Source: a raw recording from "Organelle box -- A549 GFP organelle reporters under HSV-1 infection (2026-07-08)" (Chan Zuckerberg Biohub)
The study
Live A549 human lung adenocarcinoma cells, each well carrying one GFP-tagged organelle marker, are left uninfected or given mCherry-tagged herpes simplex virus 1 (HSV-1) at MOI 3 and imaged on a spinning-disk confocal. With this marker there are 32 infected fields (wells B4, C4) and 18 uninfected fields (A4, D4).

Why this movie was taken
It is one infected field from a systematic collection pairing organelle reporters with virus and label-free images; it was not chosen for any event. Top left: GFP-PEX3 (peroxisomes), a maximum projection that may not span the cells' whole depth. Top right: label-free phase reconstructed from brightfield. Bottom left: viral mCherry, which fills infected cells. Bottom right: Hoechst (DNA). The last three are single planes. Seven frames, at 0, 3, 6, 9, 12, 15 and 18 h after virus was added; 0.351 µm per pixel. Fluorescence is reduced in size and shown at fixed contrast with gamma 0.7; the brightest parts can saturate. Bleaching, drift and focus are uncorrected. Cells can move, divide or detach unseen between frames, and fields of one well may overlap.

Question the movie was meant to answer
Do the peroxisome signal, cell shape, nuclei and viral mCherry change over 18 h after HSV-1 is added, and if so when and in which cells, compared with uninfected fields?

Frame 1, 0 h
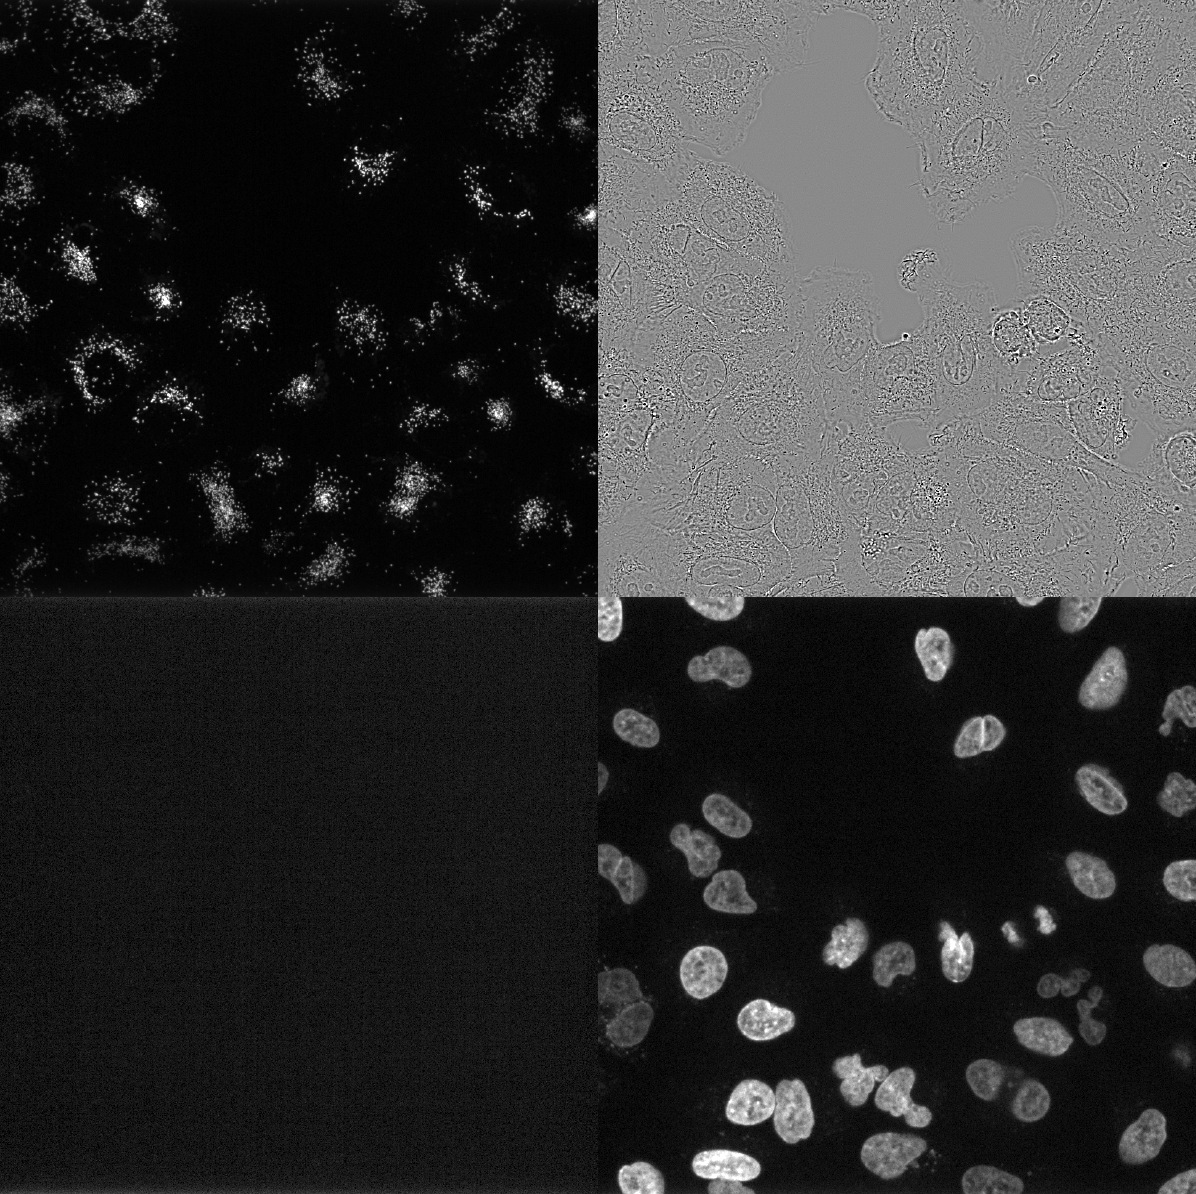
These A549 lung carcinoma cells are still in their pre-expression state, so this frame is the baseline for the infection. PEX3 sits in the peroxisome membrane, where it docks PEX19 to insert other membrane proteins; peroxisomes oxidise very-long-chain fatty acids, make plasmalogen precursors, break down peroxide and, through MAVS, support antiviral signalling. Here GFP-PEX3 marks many separate puncta, ringing the nucleus in some cells and packed to one side of it in others, probably around the microtubule-organising centre. Brightness and spread already differ between cells.

HSV-1 capsids travel along microtubules to nuclear pores and release DNA into the nucleus, where viral genes are transcribed and genomes replicated. In other cell types, herpesviruses have been reported to increase peroxisome numbers, possibly to supply plasmalogens for envelopment; whether that happens here is open.

Viral mCherry is at background, as expected before viral gene expression; this does not show whether particles have bound or entered. The cells are flat and spread around a cell-free gap. One rounded pair holds two small, compact chromatin masses, consistent with late mitosis, so at least some cells are cycling. Several nuclei are already lobed or cleft, so those shapes cannot later be credited to the virus.

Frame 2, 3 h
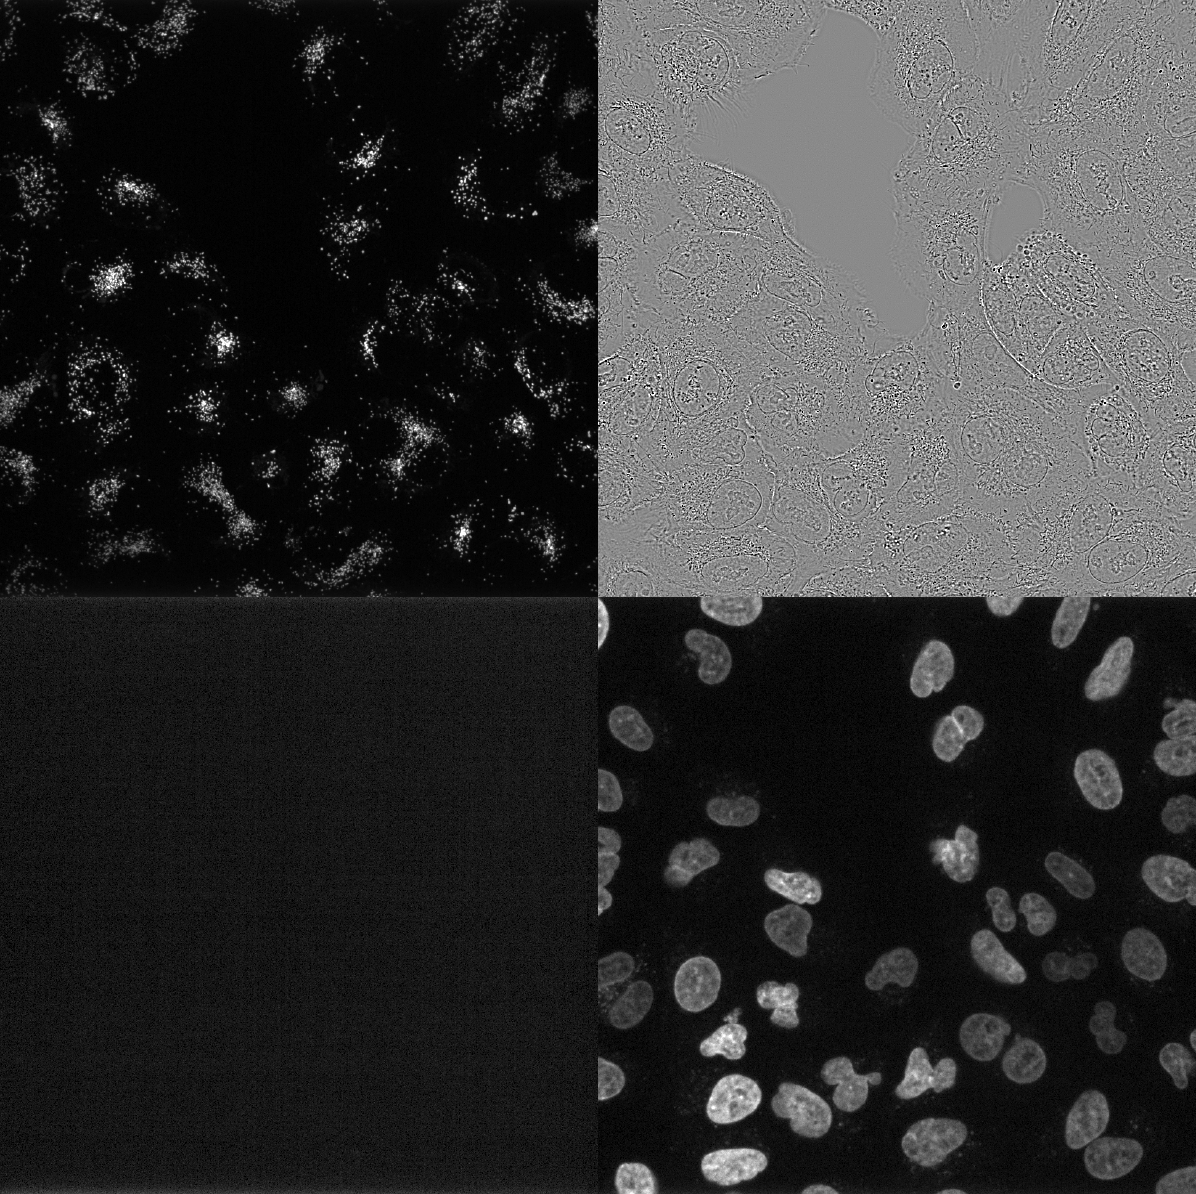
The monolayer is still behaving like a healthy, motile, cycling A549 culture, with no visible viral effect yet. The dividing pair has finished mitosis: its compact chromatin masses are now two small, decondensed nuclei side by side, and the rounded cells have flattened. Cells are also migrating into the gap. One, with a lobed nucleus and probably the cell seen just below the gap at 0 h, now bridges it and cuts off a small pocket, its peroxisomes travelling with it.

Viral mCherry remains at background. In other work HSV-1 immediate-early transcription begins within hours of entry, but the reporter must also accumulate and its chromophore mature, so infection may already be under way unseen.

PEX3 still marks separate puncta, perinuclear rings in some cells and compact clusters in others. Individual arrays have shifted as cells moved, without a consistent gain or regrouping, so any virus-driven peroxisome change has not become apparent. The nuclei keep their earlier range of shapes.

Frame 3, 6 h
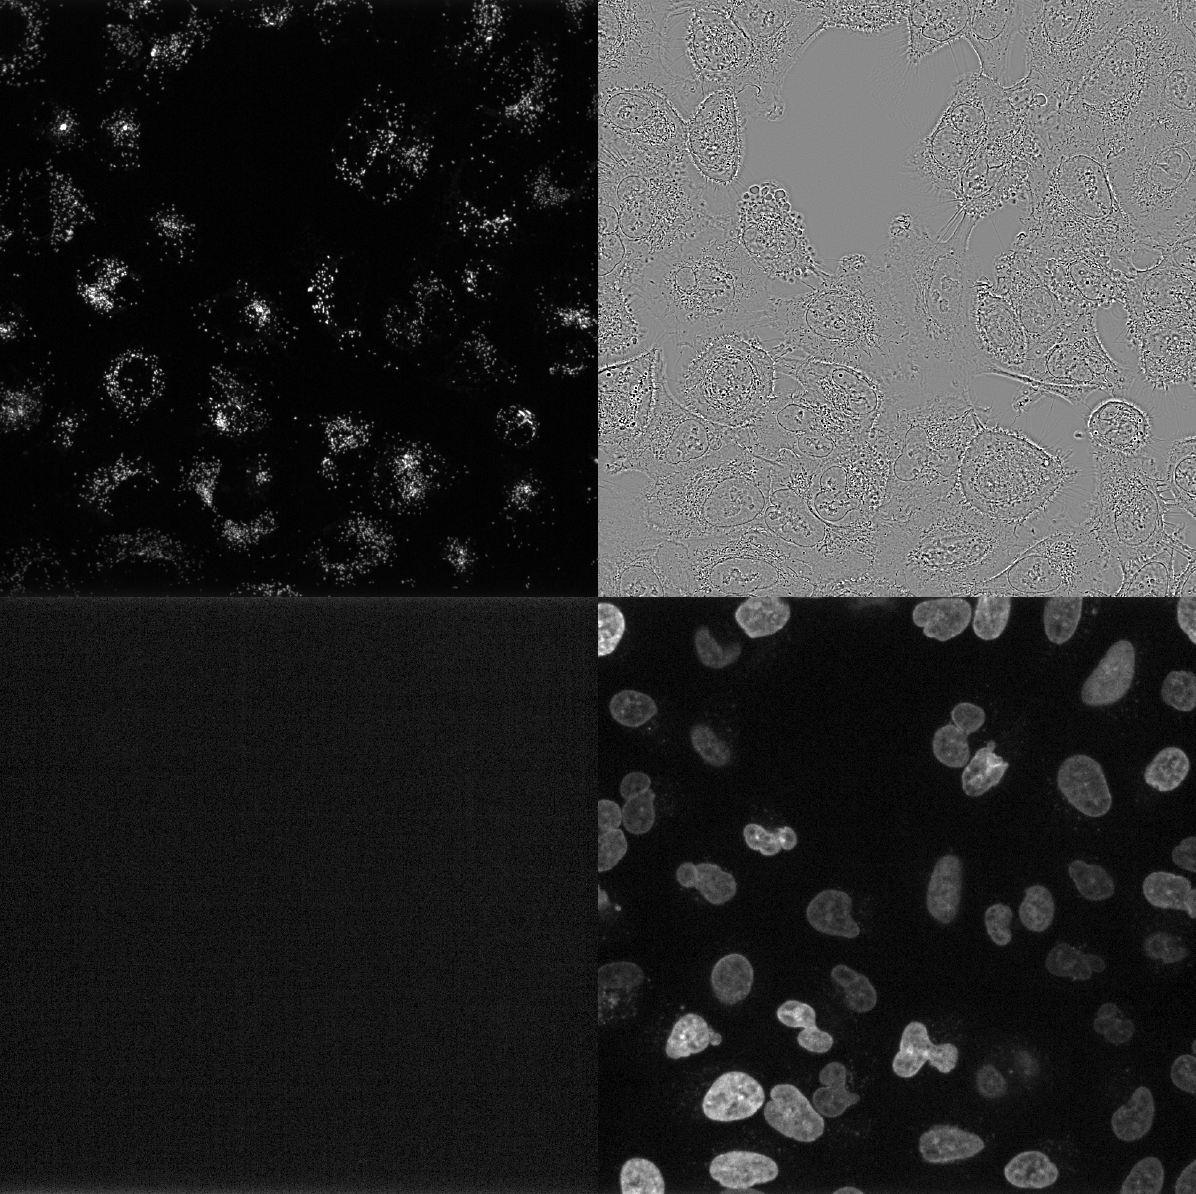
Several A549 cells are now losing spread area and adhesion, the first clear departure from the earlier healthy spreading. One cell at the gap edge has drawn in and blebbed over a compact, lobed nucleus; another is nearly spherical, but its chromatin is not condensed, arguing against mitosis. The bridging cell has probably pulled back against its neighbour, trailing retraction fibres and reopening the pocket. Two neighbouring round nuclei have dimmed and blurred, probably lifted out of the focal plane as their cell thickened.

The retreat is still local: small new gaps open between cells, yet the cell-free area is almost unchanged since 3 h, at about 11 to 12%. In uninfected fields gaps keep closing over this interval, so failure to close is itself an early difference. In Vero cells, viral ICP0 accumulates in the cytoplasm after about 5 h and dismantles microtubules (PMC2882321), so this may be a first cytopathic effect, although viral mCherry is still at background. Ordinary contraction could explain any single cell.

Peroxisomes stay punctate. Their tighter ring in one contracting cell and crowding in the rounded one probably reflect cell shape. Total PEX3 signal is about a sixth lower than at 0 h, a fall too small to separate from variation among fields.

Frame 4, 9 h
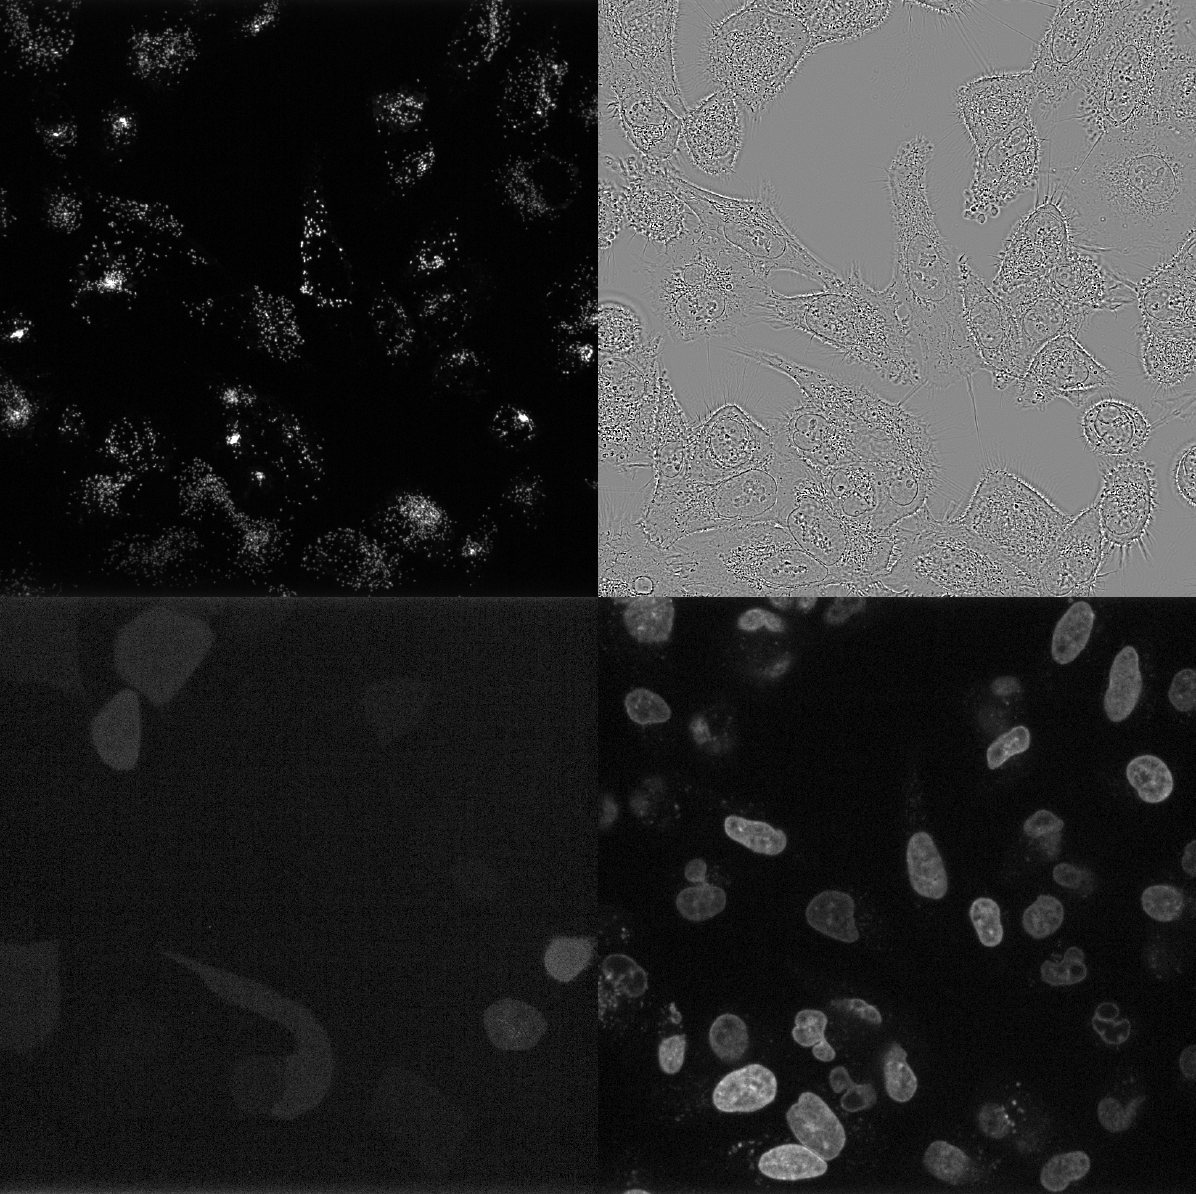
HSV-1 gene expression is now detectable: viral mCherry fills a subset of cells at differing, still low levels. The cell that had rounded by 6 h is positive, supporting viral rounding there before the reporter crossed detection. Its chromatin has withdrawn into thin rims around dark, lobed interiors, and a positive cell at the field edge shows similar rims. This fits viral replication compartments expanding and pushing host chromatin outward (PMC6832731), though no viral DNA marker confirms it.

The monolayer now retreats in earnest, its cell-free area doubling from about 12 to 22% as many cells narrow and trail retraction fibres, whereas uninfected fields keep closing their gaps. Within the field, shape does not track mCherry neatly: the elongated cell crossing the gap is negative. The blebbed cell has probably respread, also negative, so its 6 h contraction was reversible and need not have been cytopathic.

PEX3 has gathered into a tighter, brighter cluster in the rounded cell, perhaps through microtubule rearrangement or thickening. Similar clusters occur in mCherry-negative cells, so clustering does not require detectable reporter. Far from increasing, total PEX3 signal is about 30% below its 0 h level. Uninfected fields lose much less or none, so bleaching alone is an unlikely cause.

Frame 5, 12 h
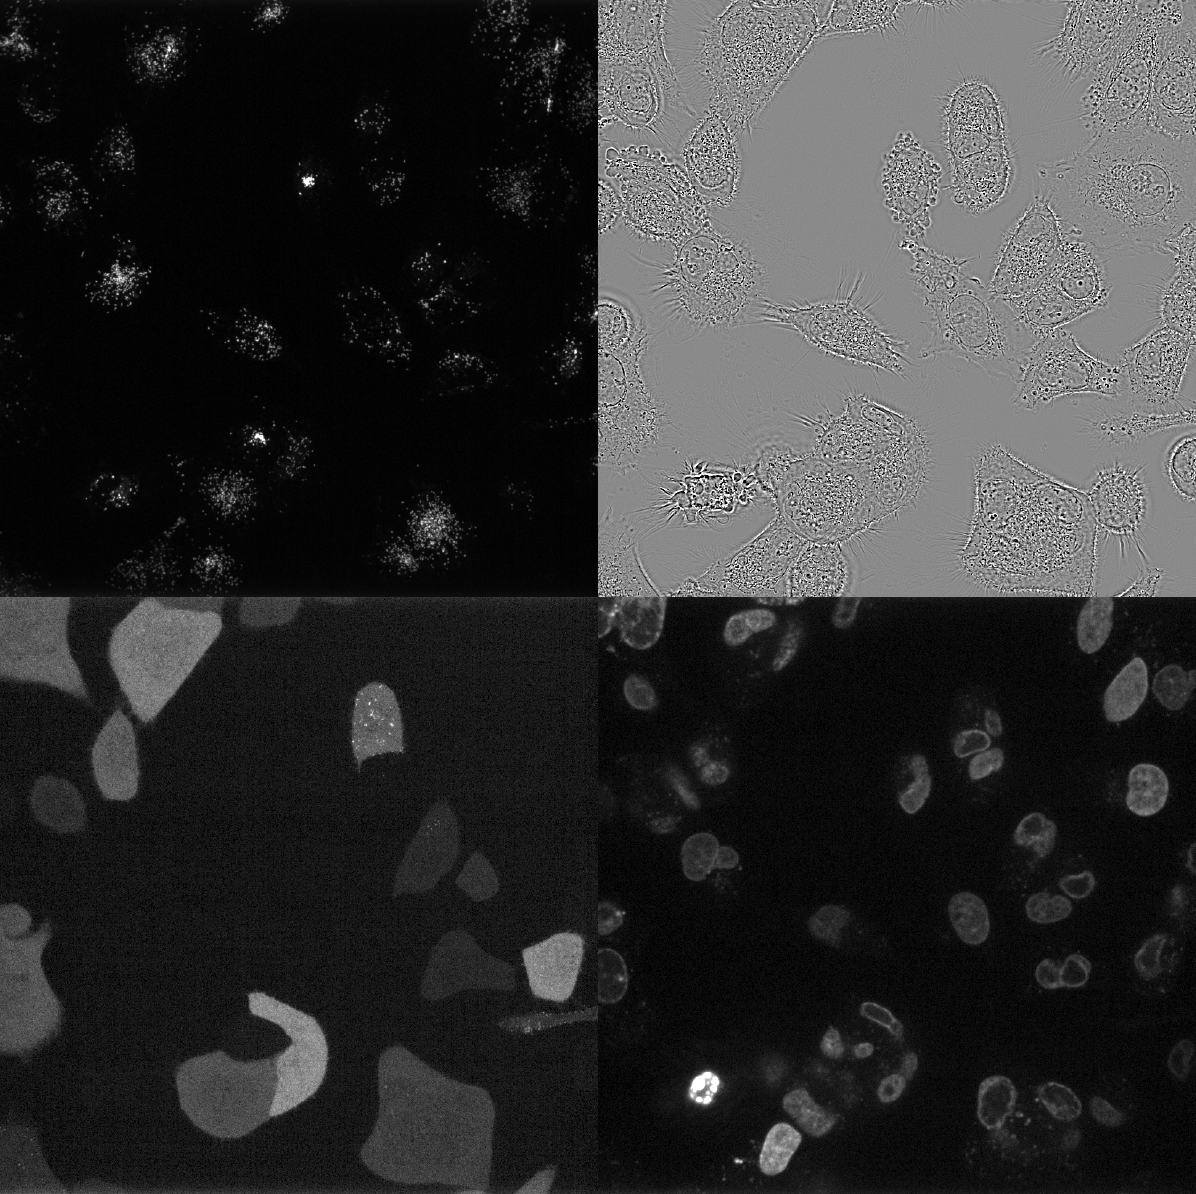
Viral gene expression is rising quickly: cells already positive at 9 h have gained much more mCherry, and several more cross detection at staggered levels. Sharp boundaries between bright, dim and negative neighbours suggest that each cell runs its own infection clock. Nuclear change now follows mCherry more closely. Many positive cells have hollow nuclei with chromatin thinned to a rim, fitting expanding replication compartments, while several negative cells keep evenly filled nuclei.

The layer keeps breaking up, with about a third of the field now cell-free and fewer neighbours in contact. The rounded positive cell has left its former site, where only a flat, mCherry-speckled strip without a nucleus remains, so it may have detached or this may be a neighbour's process. One shrunken, spiky cell has condensed, fragmented chromatin, consistent with apoptosis, yet lacks mCherry; bystander stress or an infection that failed before reporter expression could explain it.

PEX3's two tightest clusters lie in mCherry-negative cells, one of them blebbing, whereas positive cells mostly keep scattered puncta. Across the field PEX3 is more concentrated, partly because cells have shrunk, and its total signal has fallen by more than half since 0 h, with fewer and dimmer puncta. Uninfected fields show no comparable loss. Lower reporter production, fewer peroxisomes or thickened cells extending beyond the imaged depth could each contribute.

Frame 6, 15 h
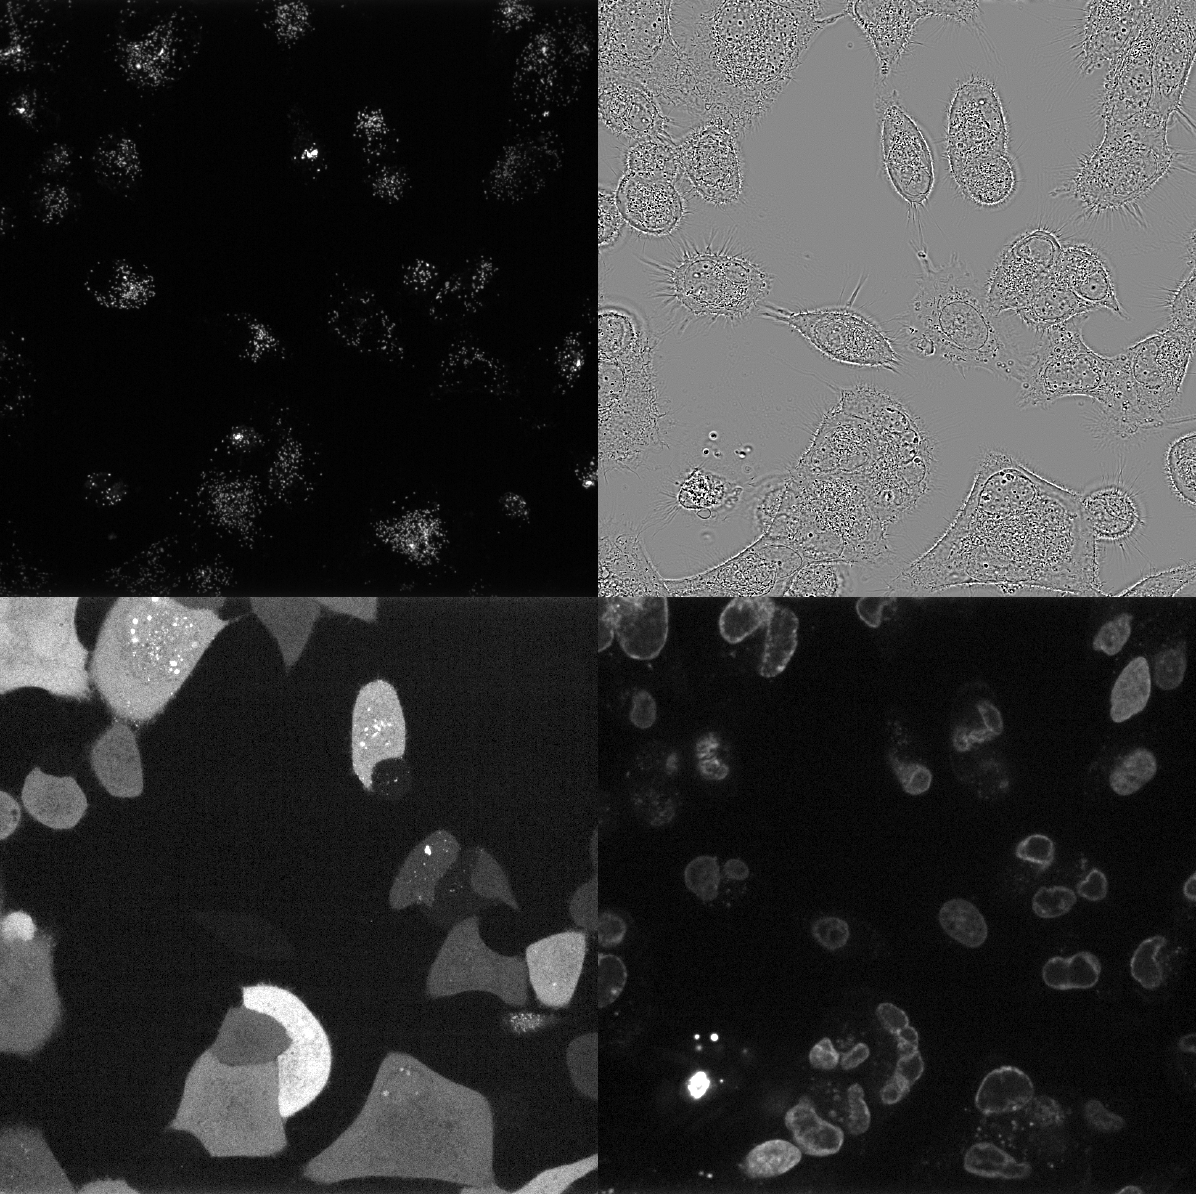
Viral expression is now appearing in slower cells while early expressers accumulate more viral product. mCherry has risen further in most positive cells, and late ones are crossing detection, including a spindle-shaped cell at the lower edge of the gap and the second cell of the oval pair, both still faint. Sharp boundaries between neighbours argue against cell fusion there. Bright mCherry puncta, already in one oval cell, now crowd near the nuclei of another strongly positive cell, and a few appear in the faint oval partner; they may be lysosomal or aggregated reporter, and cannot be called virions.

More positive cells have chromatin rims, fitting continued replication compartment growth, while two spread, negative cells keep evenly filled nuclei. The spiky dying cell has shed condensed chromatin fragments, strengthening the apoptosis reading, still without mCherry. The blebbing cell has smoothed into a spindle and remains negative, so blebbing was again reversible.

One of the 12 h mCherry-negative cells with a tight PEX3 cluster is now positive and its cluster has loosened, so "negative" there probably meant late, not uninfected. PEX3 looks denser in the rounding oval pair, probably from thickening. Monolayer retreat and PEX3 loss have both nearly halted since 12 h, even as mCherry keeps rising.

